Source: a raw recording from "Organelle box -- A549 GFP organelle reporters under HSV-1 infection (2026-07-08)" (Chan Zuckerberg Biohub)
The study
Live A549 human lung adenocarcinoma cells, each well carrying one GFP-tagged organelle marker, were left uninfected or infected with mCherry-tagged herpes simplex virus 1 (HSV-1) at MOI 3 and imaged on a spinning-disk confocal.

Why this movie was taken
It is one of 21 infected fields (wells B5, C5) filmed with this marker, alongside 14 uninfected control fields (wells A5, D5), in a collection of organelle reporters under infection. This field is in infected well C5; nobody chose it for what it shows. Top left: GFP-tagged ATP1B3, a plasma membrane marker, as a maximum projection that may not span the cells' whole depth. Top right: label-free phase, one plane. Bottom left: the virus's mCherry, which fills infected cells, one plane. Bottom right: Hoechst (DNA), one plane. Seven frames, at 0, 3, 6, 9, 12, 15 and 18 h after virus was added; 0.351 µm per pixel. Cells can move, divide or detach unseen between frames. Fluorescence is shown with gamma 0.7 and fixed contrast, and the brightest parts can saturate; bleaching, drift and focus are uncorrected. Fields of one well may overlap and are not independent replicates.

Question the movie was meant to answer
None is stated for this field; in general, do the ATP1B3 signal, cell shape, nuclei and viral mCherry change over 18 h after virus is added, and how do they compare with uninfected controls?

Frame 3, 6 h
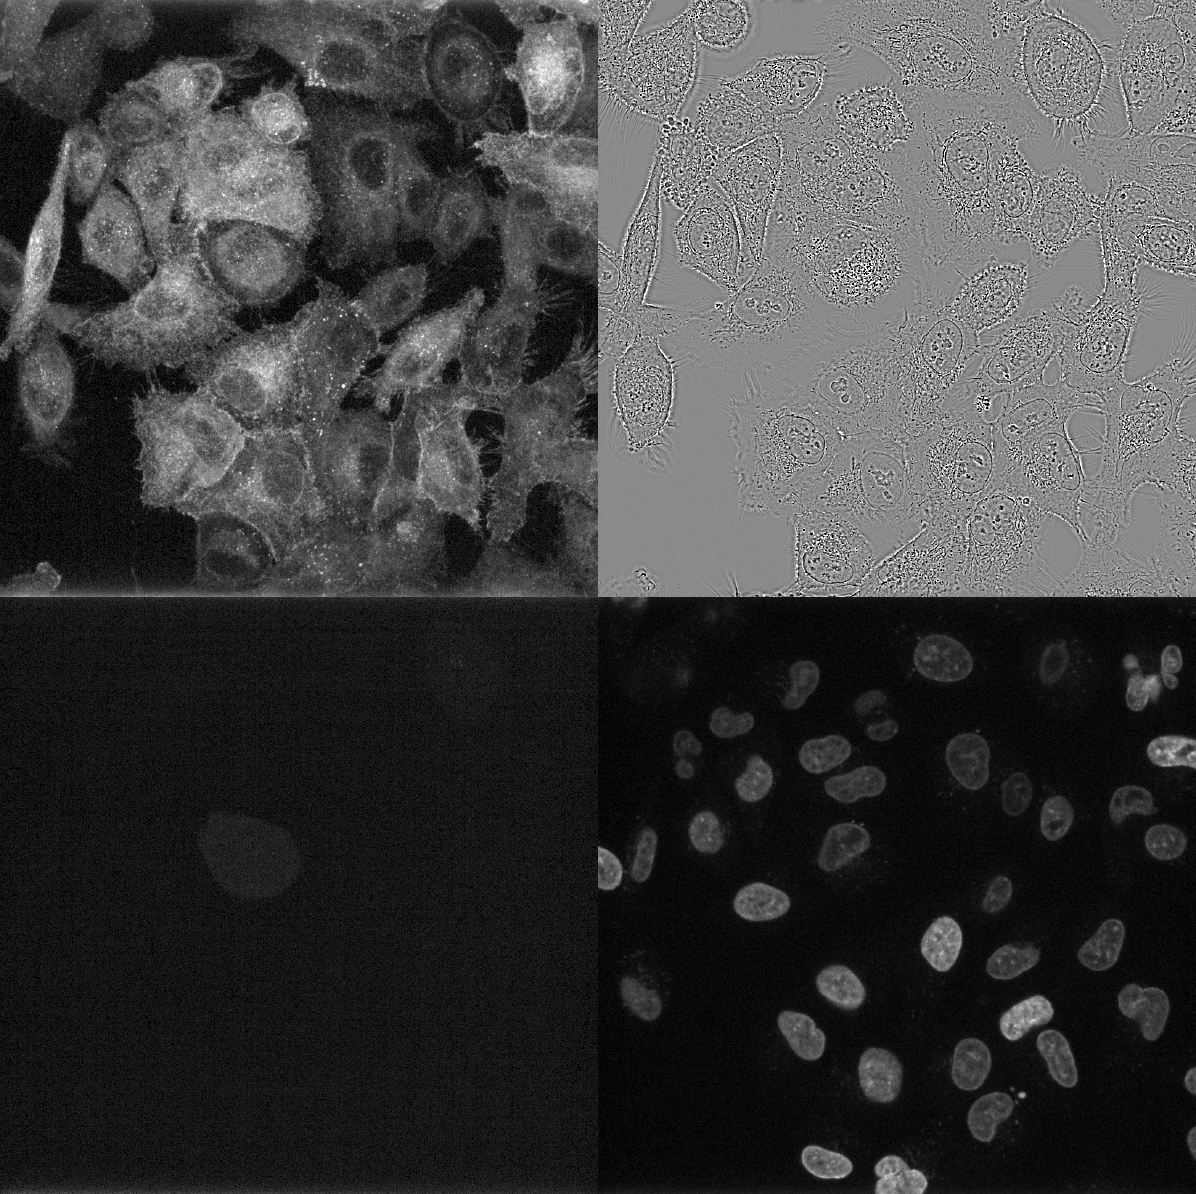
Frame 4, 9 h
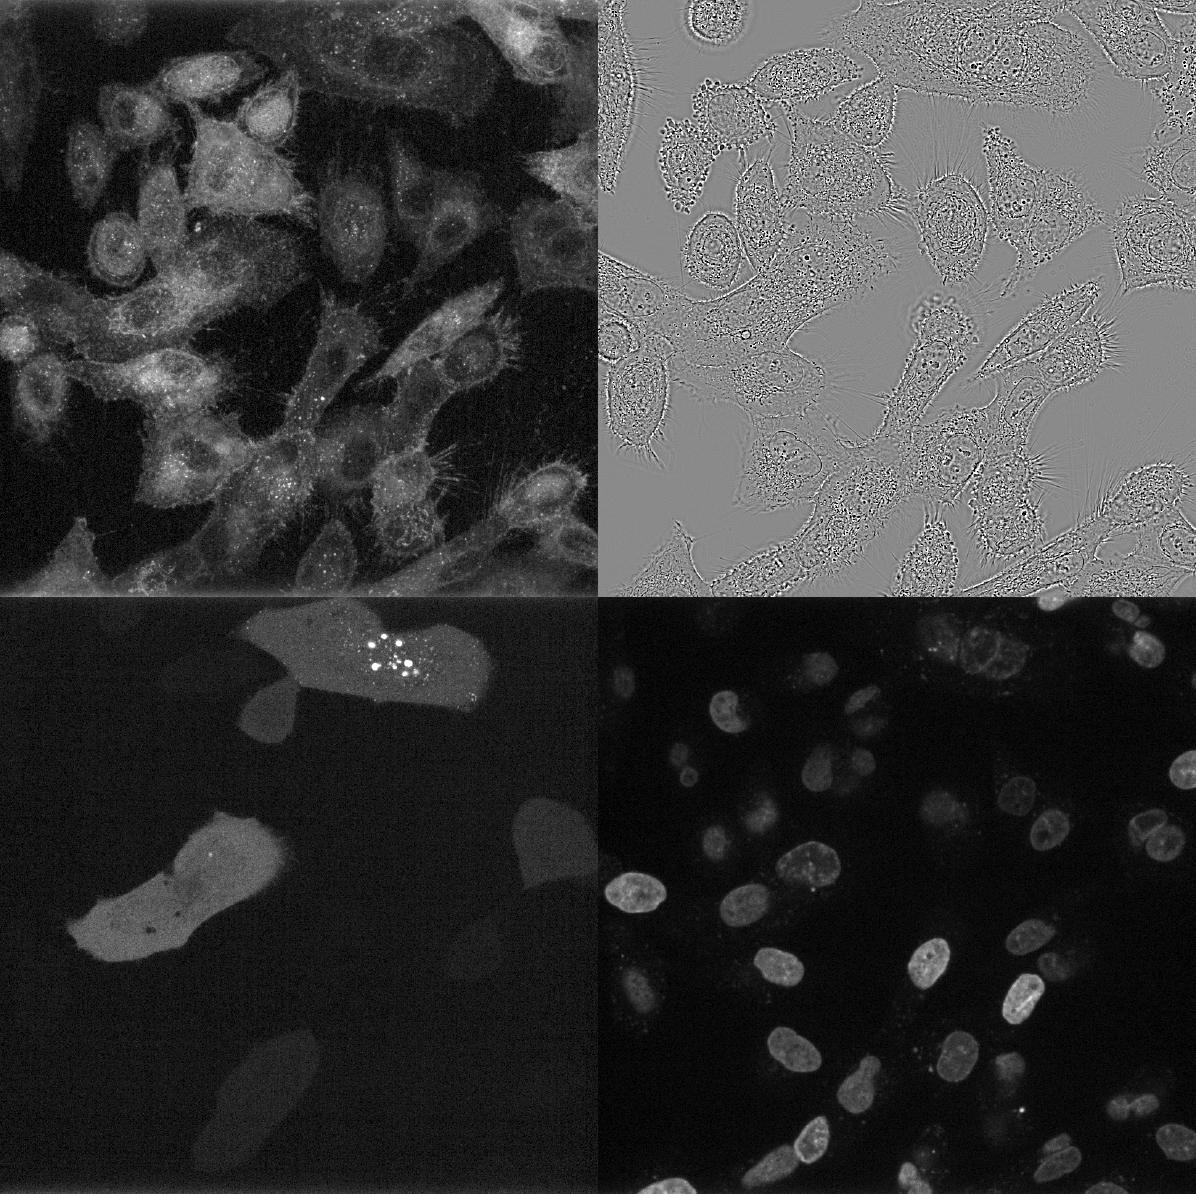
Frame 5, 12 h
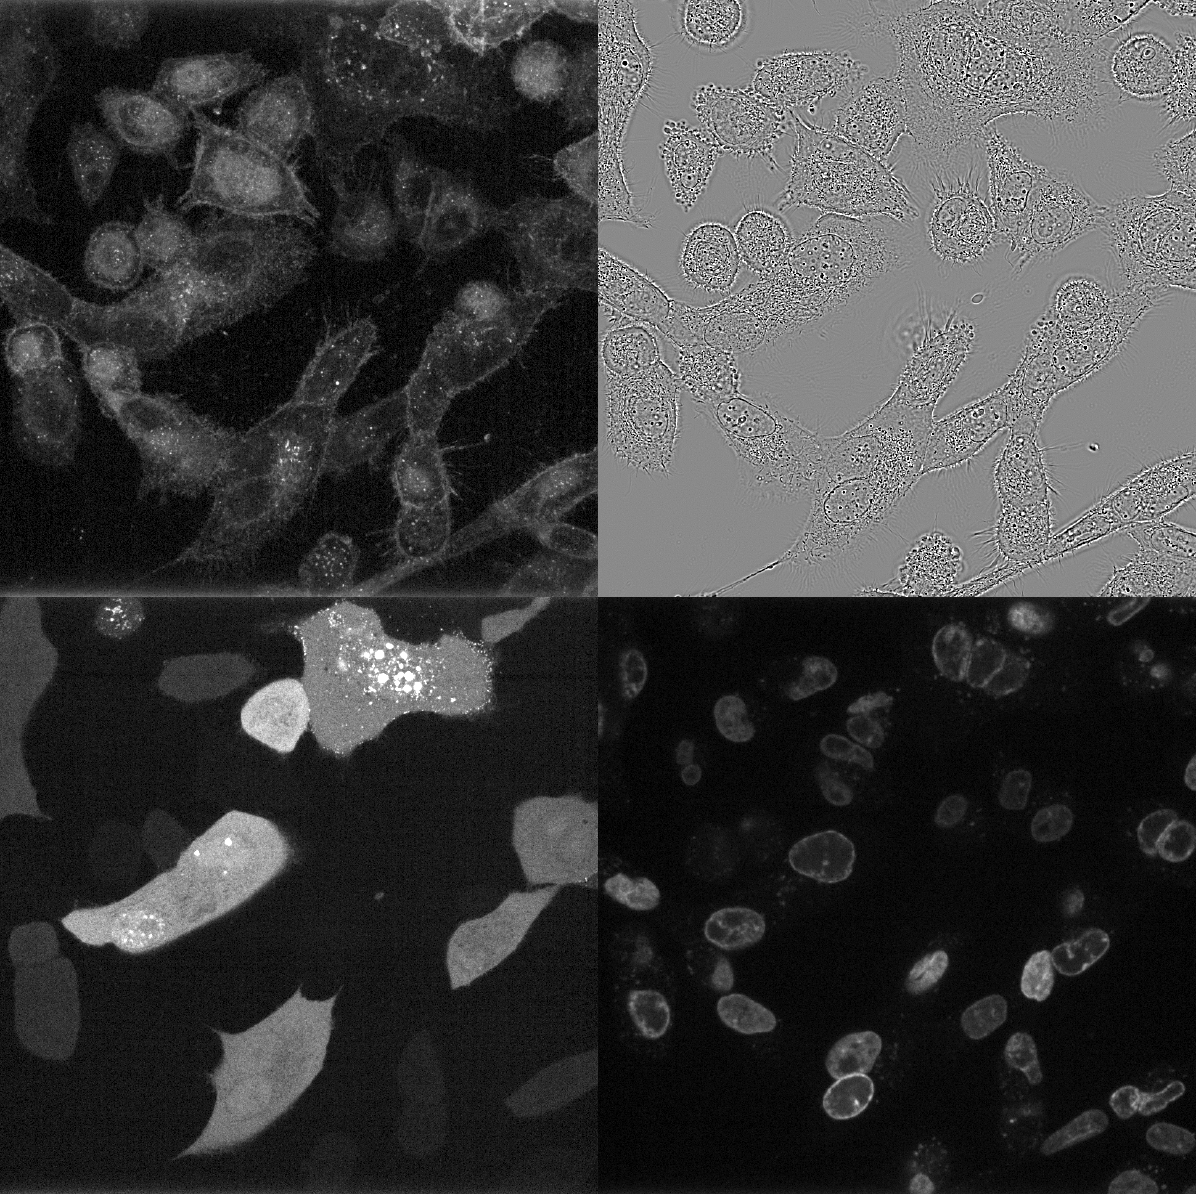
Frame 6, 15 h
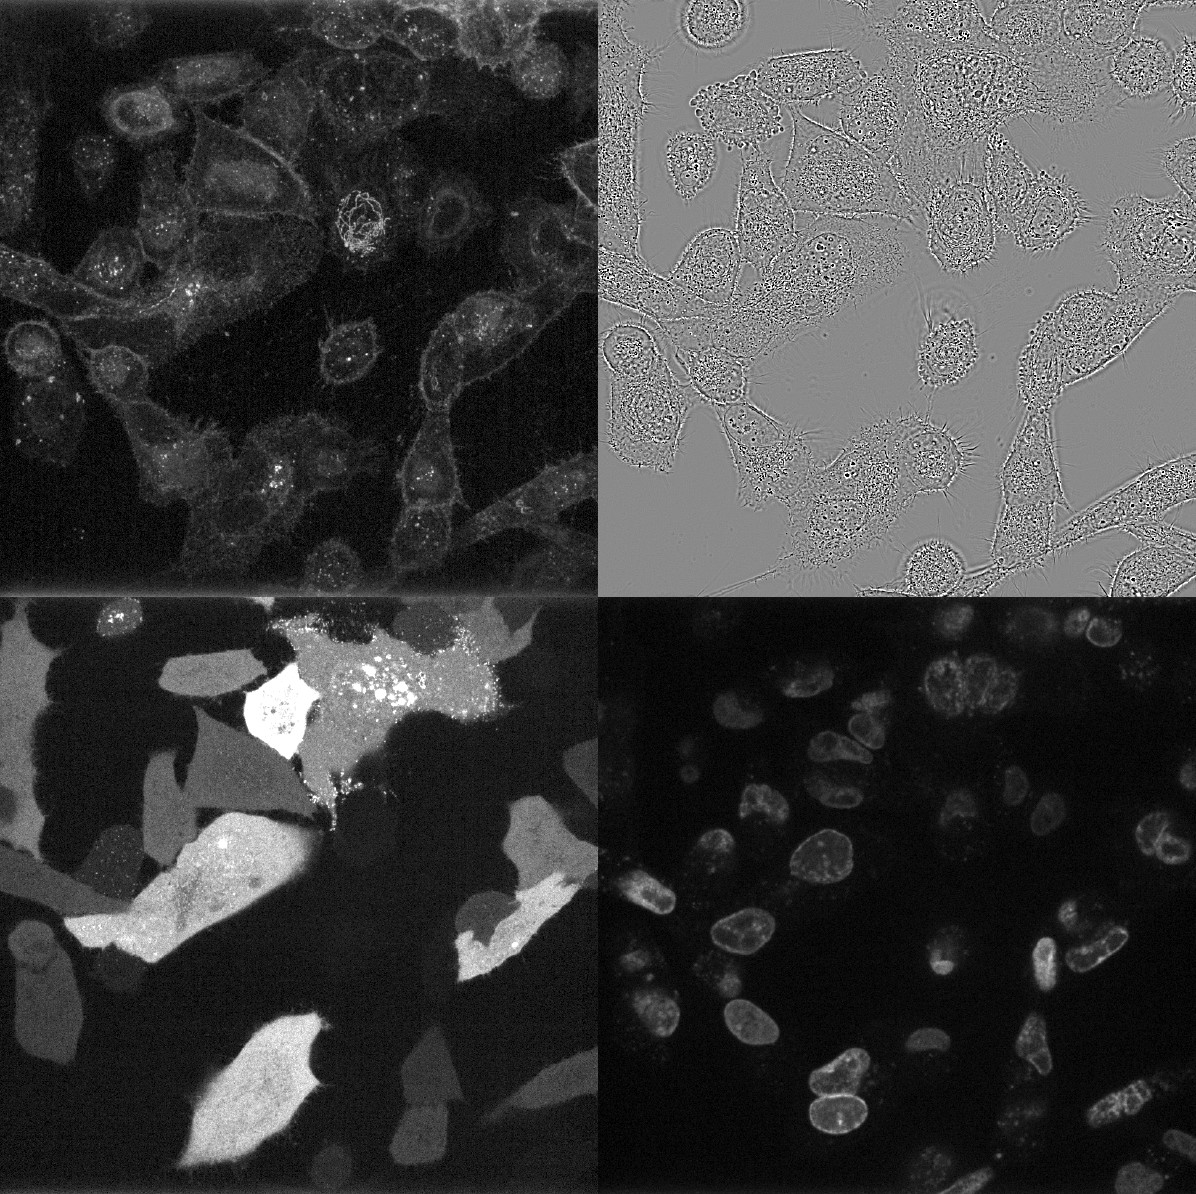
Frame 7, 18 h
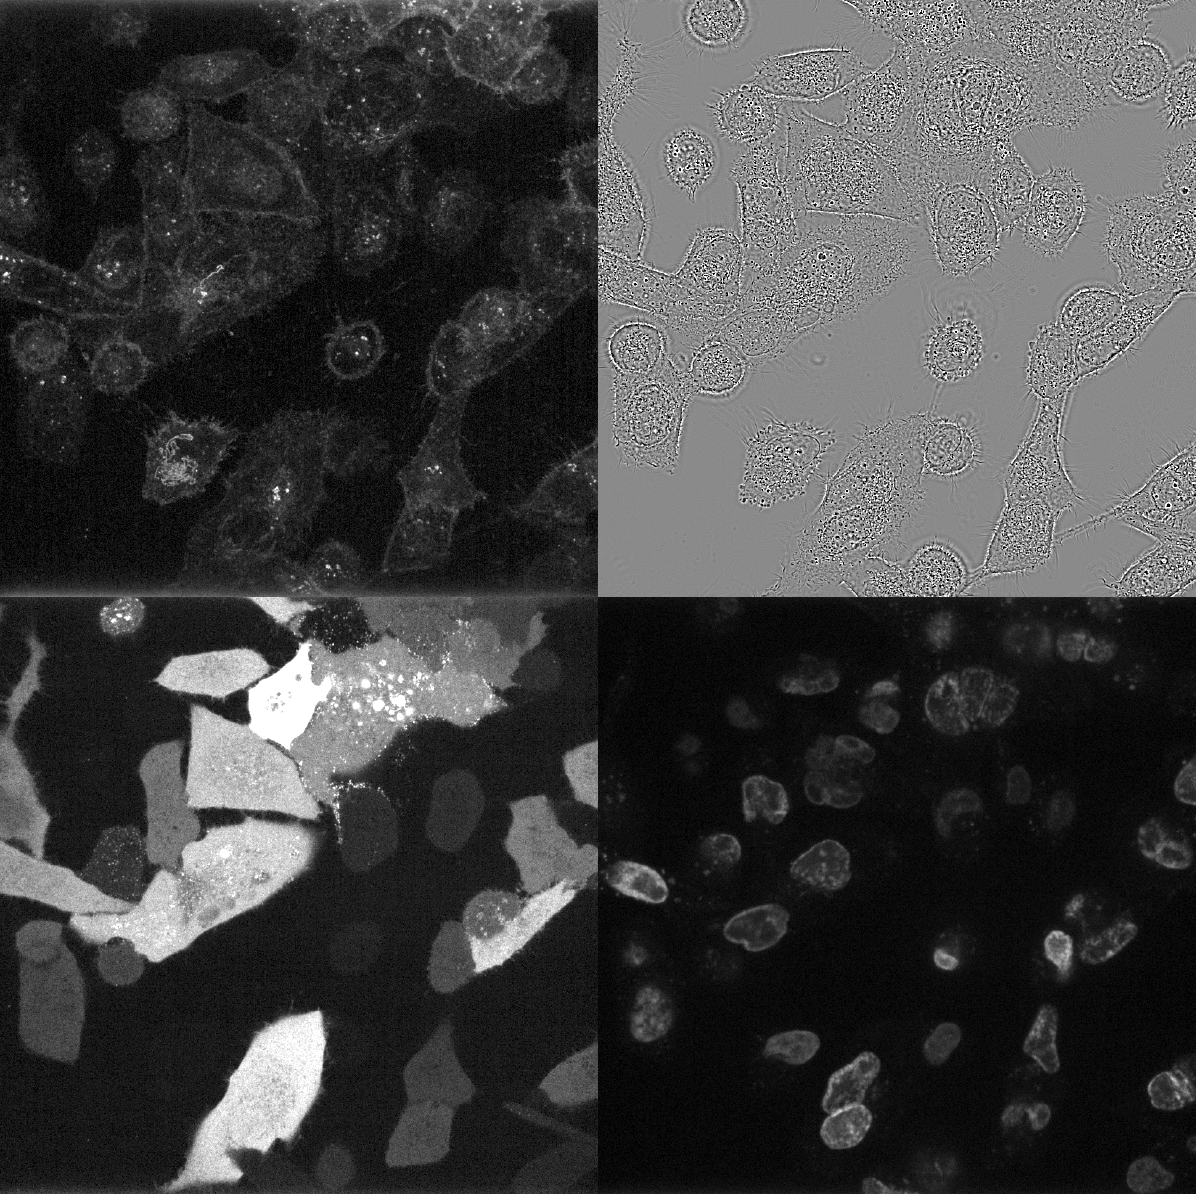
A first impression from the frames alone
ATP1B3 forms transient bright curled ridges in cells with little or no viral reporter. The frames show the pump subunit gathered into bright, worm-like ridges over one cell at 15 h. By 18 h that cell has puncta instead, and a different, isolated cell beside the lower two-nucleus body shows the ridges. Fainter curled ridges are already present in a few cells at 9 h. The notes report similar ridges in another infected field and none evident in three uninfected ones. They stand out because the rest of the layer has lost most of its ATP1B3. The ridges may be surface membrane folded as a spread cell contracts. They could instead be tubular endosomes or endoplasmic reticulum, or the first stage of internalisation into puncta. Their absence from the brightest mCherry cells argues against strong reporter expression as a requirement.

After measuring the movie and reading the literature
Surface pump briefly forms tangles in infected wells
In eight cells across three herpes-infected fields, a protein that normally coats the cell surface appeared in a single three-hour snapshot as a tangle of worm-like lines near the nucleus; where a later snapshot existed the tangle was gone, usually leaving dots.

Not testable here: whether the lines are inside the cell or on its surface, which organelle they are, and whether virus causes them. The frames are maximum projections with one marker, taken every 3 h.

What is seen is clear. ATP1B3 is a subunit of the sodium pump and should mark the cell surface. In infected field C5_8, cell A at 15 h and cell B at 18 h each show a bright tangle of curled lines, apparently about 1 µm wide, unsaturated, while neighbours do not change. I found six more such cells in two further infected fields, giving 8 cells in 3 of 3 infected fields from two wells. I saw none in 3 of 3 uninfected fields. Two automated detectors could not separate infected from control, and one failed a spike-in test. The control comparison therefore rests on unblinded viewing, helped by the fact that strong tangles pasted into control cells remain visible. It covers three control fields, not all fourteen.

The tangle was gone in the next frame in 7 of 7 cells that had one. Puncta followed in 6; one cell was left with diffuse granular signal. Puncta also came before the tangle in several cells, so a simple tangle-to-puncta sequence is not shown.

The reader's link to little or no viral reporter holds for only 4 of 8. Strictly, 4 of 8 tangles fall in the first clearly mCherry-positive frame, two are weak or borderline, one is a frame earlier and one a frame later. The cells were picked for their tangles, and many cells turned positive without one being caught, so proximity to onset is a lead, not a rate.

I favour an internal juxtanuclear compartment, Golgi/TGN or recycling endosomes, at about 60%. The lines sit beside or over intact nuclei, some cells have a separate rim, and several are spread. The projection could have flattened upper-surface folds into this pattern, so that rival stands at about 18%. Limited depth could also make one tall cell's tangle appear or vanish. Gamma and downsampling alter contrast and width but would not create a tangle in one cell.

No paper accompanies the data. The nearest paper I opened, PMC7948757, shows Golgi compaction then fragmentation in staged HSV-1 infection. PMC9262197 shows tubular then punctate Golgi. What remains new is ATP1B3-GFP in such a tangle in single live frames. Hollinshead 2012 could not be opened. Next: z-stacks every few minutes with organelle markers and a surface quencher, and blind scoring of all 35 fields.

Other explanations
1. Surface folds or ruffles flattened by the projection (about 18%). For: B contracts between 15 and 18 h, A is retracted, and lines over the nucleus could be on the upper surface. Against: C, F, G, K are spread or elongated; lines do not reach the rim; many rounded cells have smooth rims. Not excluded.
2. Mitochondria or ER carrying tag or autofluorescence (about 13%). For: HSV-1 makes mitochondria elongated and branched (PMC9262197). Against: lines are compact, absent from outer cytoplasm, gone in 3 h.
3. Stress, density or contraction unrelated to virus (about 7%). For: B is barely above background. Against: none in 3 controls, but those are denser and brighter and few of their cells are isolated or retracting.
4. Acquisition or display artefact (about 2%). Against: one cell changes while neighbours in the frame do not; 0-1 saturated pixels in A and B.

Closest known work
NEAREST OPENED: PMC7948757 (passages): HSV-1 timestamp reporter; Golgi compacts through stages 1-3 then fragments, early endosomes gather at the juxtanuclear region then respread. Same: juxtanuclear remodelling then dispersal, staged per cell. Differs: no ATP1B3 mentioned in the passages I read, and no one-frame bright tangle. Its Fig. 3 caption is the one to compare.
PMC9262197 (passages): GM130 tubular early and punctate late in fixed HSV-1 infected U2OS (Fig. 6); branched mitochondria (Fig. 5). Different markers, fixed cells for Golgi.
PMC8262985 (passages): HSV-1 envelopes from recently retrieved plasma membrane; long transferrin receptor tubules after CHMP4C depletion. Different cargo and a depletion.
PMC11760598 (passages): early Rab10 tubular recycling domain in cytomegalovirus. Different virus and marker.
PMC7539533 (passages): HSV-1 surface proteome; no ATP1B3 passage surfaced; tables not read.
PMC11406995 (passages): only a citation lead to Hollinshead 2012, PMC3492727 (attempted, unavailable), endocytic tubules in HSV envelopment; contents untested.
LEFT AS NEW: only the ATP1B3-GFP tangle in single live frames, seen in 8 cells.

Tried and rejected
An absolute ridge count was dominated by cell borders and did not separate infected from control. A relative ridge-density detector ranked A top (107), but control debris reached 59 at 12 h and control 0 h edges 65; it scored B only 11, F 16 and K 0, and failed to find tangles pasted into controls. Its control results are not used. An absolute-curvature detector recovered pasted A and C (medians 130-139 and 163-179), but natural control maxima reach 145, above native A (130) and far above B, E, F, K (70, 38, 61, 10), so it does not separate the groups. No automated measure therefore supports infected versus control; that rests on unblinded viewing with visible spike-ins. Rejected: absence from strong mCherry cells (G at 156); a general '7 of 8 at onset' statement, which treated borderline cells as positive.

